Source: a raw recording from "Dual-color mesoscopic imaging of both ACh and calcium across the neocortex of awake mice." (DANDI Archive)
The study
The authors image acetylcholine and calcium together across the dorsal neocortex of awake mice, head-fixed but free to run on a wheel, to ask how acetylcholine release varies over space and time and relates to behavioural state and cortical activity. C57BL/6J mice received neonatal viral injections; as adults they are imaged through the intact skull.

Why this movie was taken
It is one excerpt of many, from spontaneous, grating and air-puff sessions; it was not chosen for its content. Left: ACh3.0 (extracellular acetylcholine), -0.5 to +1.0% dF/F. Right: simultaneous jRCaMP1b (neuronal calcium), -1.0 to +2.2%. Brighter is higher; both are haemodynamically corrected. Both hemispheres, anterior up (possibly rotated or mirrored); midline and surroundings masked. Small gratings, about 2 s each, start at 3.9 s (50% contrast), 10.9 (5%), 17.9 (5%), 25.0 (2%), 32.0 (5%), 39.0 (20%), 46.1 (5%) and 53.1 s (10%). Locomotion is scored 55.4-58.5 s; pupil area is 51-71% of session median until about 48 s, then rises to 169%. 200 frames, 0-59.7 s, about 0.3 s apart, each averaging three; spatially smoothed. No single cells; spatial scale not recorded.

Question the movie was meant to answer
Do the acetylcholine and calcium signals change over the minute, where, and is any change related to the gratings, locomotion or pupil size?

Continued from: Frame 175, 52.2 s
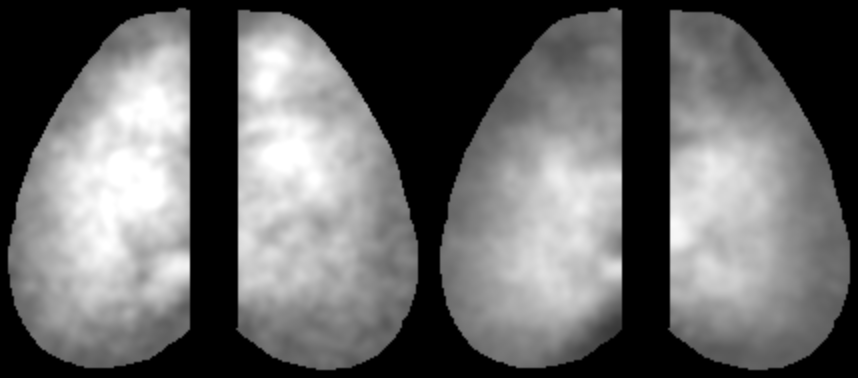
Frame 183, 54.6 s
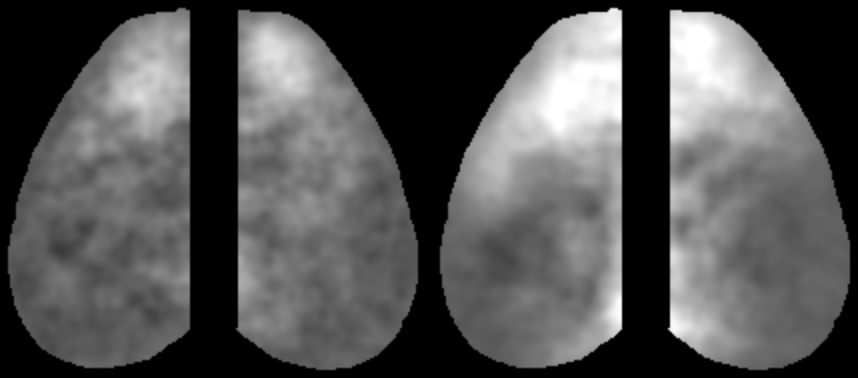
Acetylcholine stays high for about 2 s as the animal nears its scored run, unlike the earlier bursts, most of which lost half their height within half a second. After its 52.2 s peak ACh3.0 dips only partly by 53.1 s, climbs again at 53.4 s, most in medial frontal cortex on both sides, and remains raised from frontal to parietal cortex through 54.3 s. At 54.6 s the rest of cortex drops to near baseline in one step, while medial frontal cortex is still raised. Cholinergic axons probably keep releasing throughout, and longest frontally.

Neurons are sustained too. Calcium stays high from 52.2 s and peaks at 53.4 s over most of cortex, saturating from frontolateral to posterior cortex in one hemisphere and high in the other; by 53.7 s the ceiling is confined to a frontolateral patch and the posteromedial edge, while much of cortex remains well raised. The 10% grating starts at 53.1 s and may add to this, but activity was high beforehand and reaches far beyond visual cortex, so arousal is the likelier driver.

At 54.6 s frontal neurons, probably secondary motor, surge on both sides with the posteromedial edge, while lateral posterior cortex quietens. This comes 0.8 s before scored running and may be movement preparation, but the wheel had already averaged 0.9 cm/s over 51-54 s, so unscored movement could explain it. Motion could sharpen the one-step surges.

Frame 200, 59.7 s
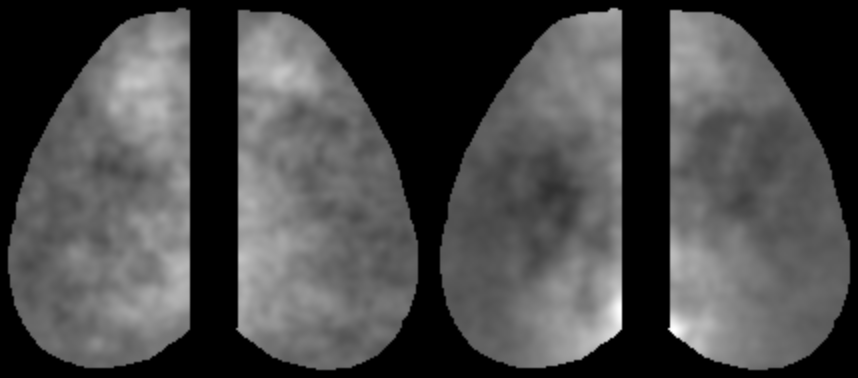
Running engages posterior neurons much more clearly than cholinergic axons here. Lateral posterior cortex falls quiet at 54.9-55.2 s while frontal calcium stays raised. As running is scored from 55.4 s, frontal calcium has halved from its surge but persists near 0.9%, and posteromedial cortex, probably retrosplenial, becomes strongly active on both sides. Activity spreads through central to posterior cortex by 56.1-57.0 s, sags at 57.6 s, and surges again at 58.2-58.5 s, now including frontal cortex, as the run ends. In other mice, locomotion also recruits retrosplenial and visual areas; the last grating has ended.

ACh3.0 rises modestly in parietal cortex at 55.5-55.8 s, then dips to about -0.4% in lateral frontal cortex of both hemispheres at 56.4 s and recovers within about a second. Calcium is also locally low there, and fine lines appear in frontal calcium, so vessel dilation or motion is a likely cause, though release may fall.

Acetylcholine climbs in medial frontal cortex from 57.9 s, before the run is scored to end, peaks at 58.8 s with strong frontal calcium, and persists more weakly at 59.7 s. Central and parietal neurons fall quiet at 59.4 s before posteromedial calcium recovers. Frontal release thus brackets this one run, perhaps marking behavioural transitions, although in other mice cholinergic axons rise before walking and decline slowly at its end (PMC10238096). A large pupil does not guarantee high acetylcholine everywhere.

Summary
Basal forebrain axons supply the dorsal cortex with acetylcholine, which acetylcholinesterase clears quickly, while local neurons generate their own activity. In this mouse, ACh3.0 reported brief, bilateral bursts about every 3 s, probably from shared cholinergic drive: at 1.5, 3.9, 9.0, 12.6, 14.4, 17.1, 18.9, 21.3, 25.2, 28.5, 32.4, 35.1, 41.1 and 43.5 s, and strongest at 46.5 and 52.2 s, both saturating. Most stayed above half their height for 0.4-0.7 s, with lows between many of them. The exception began at 52 s and lasted about 2.5 s.

Neuronal calcium joined unevenly: weak at 9.0 s, modest at 41.1 s, strong at 12.6 and 46.5 s, and ahead of the acetylcholine peak at 32.1 and 42.9 s. Posterior neurons repeatedly fell quiet together, as at 13.2, 20.7 and 29.1 s, sometimes with acetylcholine near baseline.

Release was also regional at times: the 18.9 s burst spared anterior frontal cortex, and after the long plateau acetylcholine outlasted elsewhere in frontal cortex at 54.6 s. During the scored run, posteromedial neurons were strongly active from 55.5 s, while acetylcholine was modest and dipped at 56.4 s. At 59.7 s, frontal acetylcholine and posteromedial calcium remained raised.

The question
Partly. Both signals clearly change: acetylcholine mainly from medial frontal to parietal cortex, calcium mainly in central, parietal and posteromedial cortex, and frontally before and at the end of the run.

One grating probably evoked a visual response: a focal, one-sided posterior calcium rise at 39.3 s, where stronger gratings act in another session of this mouse. The 50% grating evoked none that is clear. Acetylcholine bursts peaked within about a second of five of eight onsets (3.9, 18.9, 25.2, 32.4, 46.5 s), but bursts are so frequent that about one in nine random alignments does as well, the 46.5 s burst was climbing before its grating, and stronger gratings in the other session had no consistent effect. A link is not shown.

Pupil and acetylcholine do not track simply: bursts occur while the pupil is small, and mostly low values persist in early dilation (48.0-51.6 s). The prolonged release at 52.2-54.3 s does come with a larger pupil and unscored wheel movement averaging 0.9 cm/s. Calcium rises posteriorly during the single run; acetylcholine does not rise broadly. One run cannot establish a relation, and motion or blood-volume residue remains possible.

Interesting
1. Posterior neurons pause together, often within about 0.6 s of a burst (13.2, 21.9 and 29.1 s). These may be cortical down states or post-burst inhibition. I am moderately sure that the troughs recur, but less sure that they are neuronal; several falls are faster than jRCaMP1b's half-decay of about 0.5 s (PMC4846379), and vessel-like lines appear at 47.1 s. Record spikes there while imaging, with calcium-insensitive fluorophore controls.

2. Bursts differ in reach and duration: central to parietal at 18.9 s, broad and long at 52.2-54.3 s, frontal last at 54.6 s. Separate basal forebrain groups may serve each region. I am fairly sure of these patterns, less sure of the weak, intermittent posterior bias at 38-41 s, and unsure of the cause. Image cholinergic axons in both regions, and use a non-binding ACh3.0 mutant to measure blood residue.

3. Frontal acetylcholine is high before the run and climbs again as it ends, peaking at 58.8 s, perhaps marking transitions. Confidence is low from one run with wheel movement before it. Align many runs to onset and offset with face and body video, then silence frontal-projecting cholinergic axons and test whether starting or stopping changes.

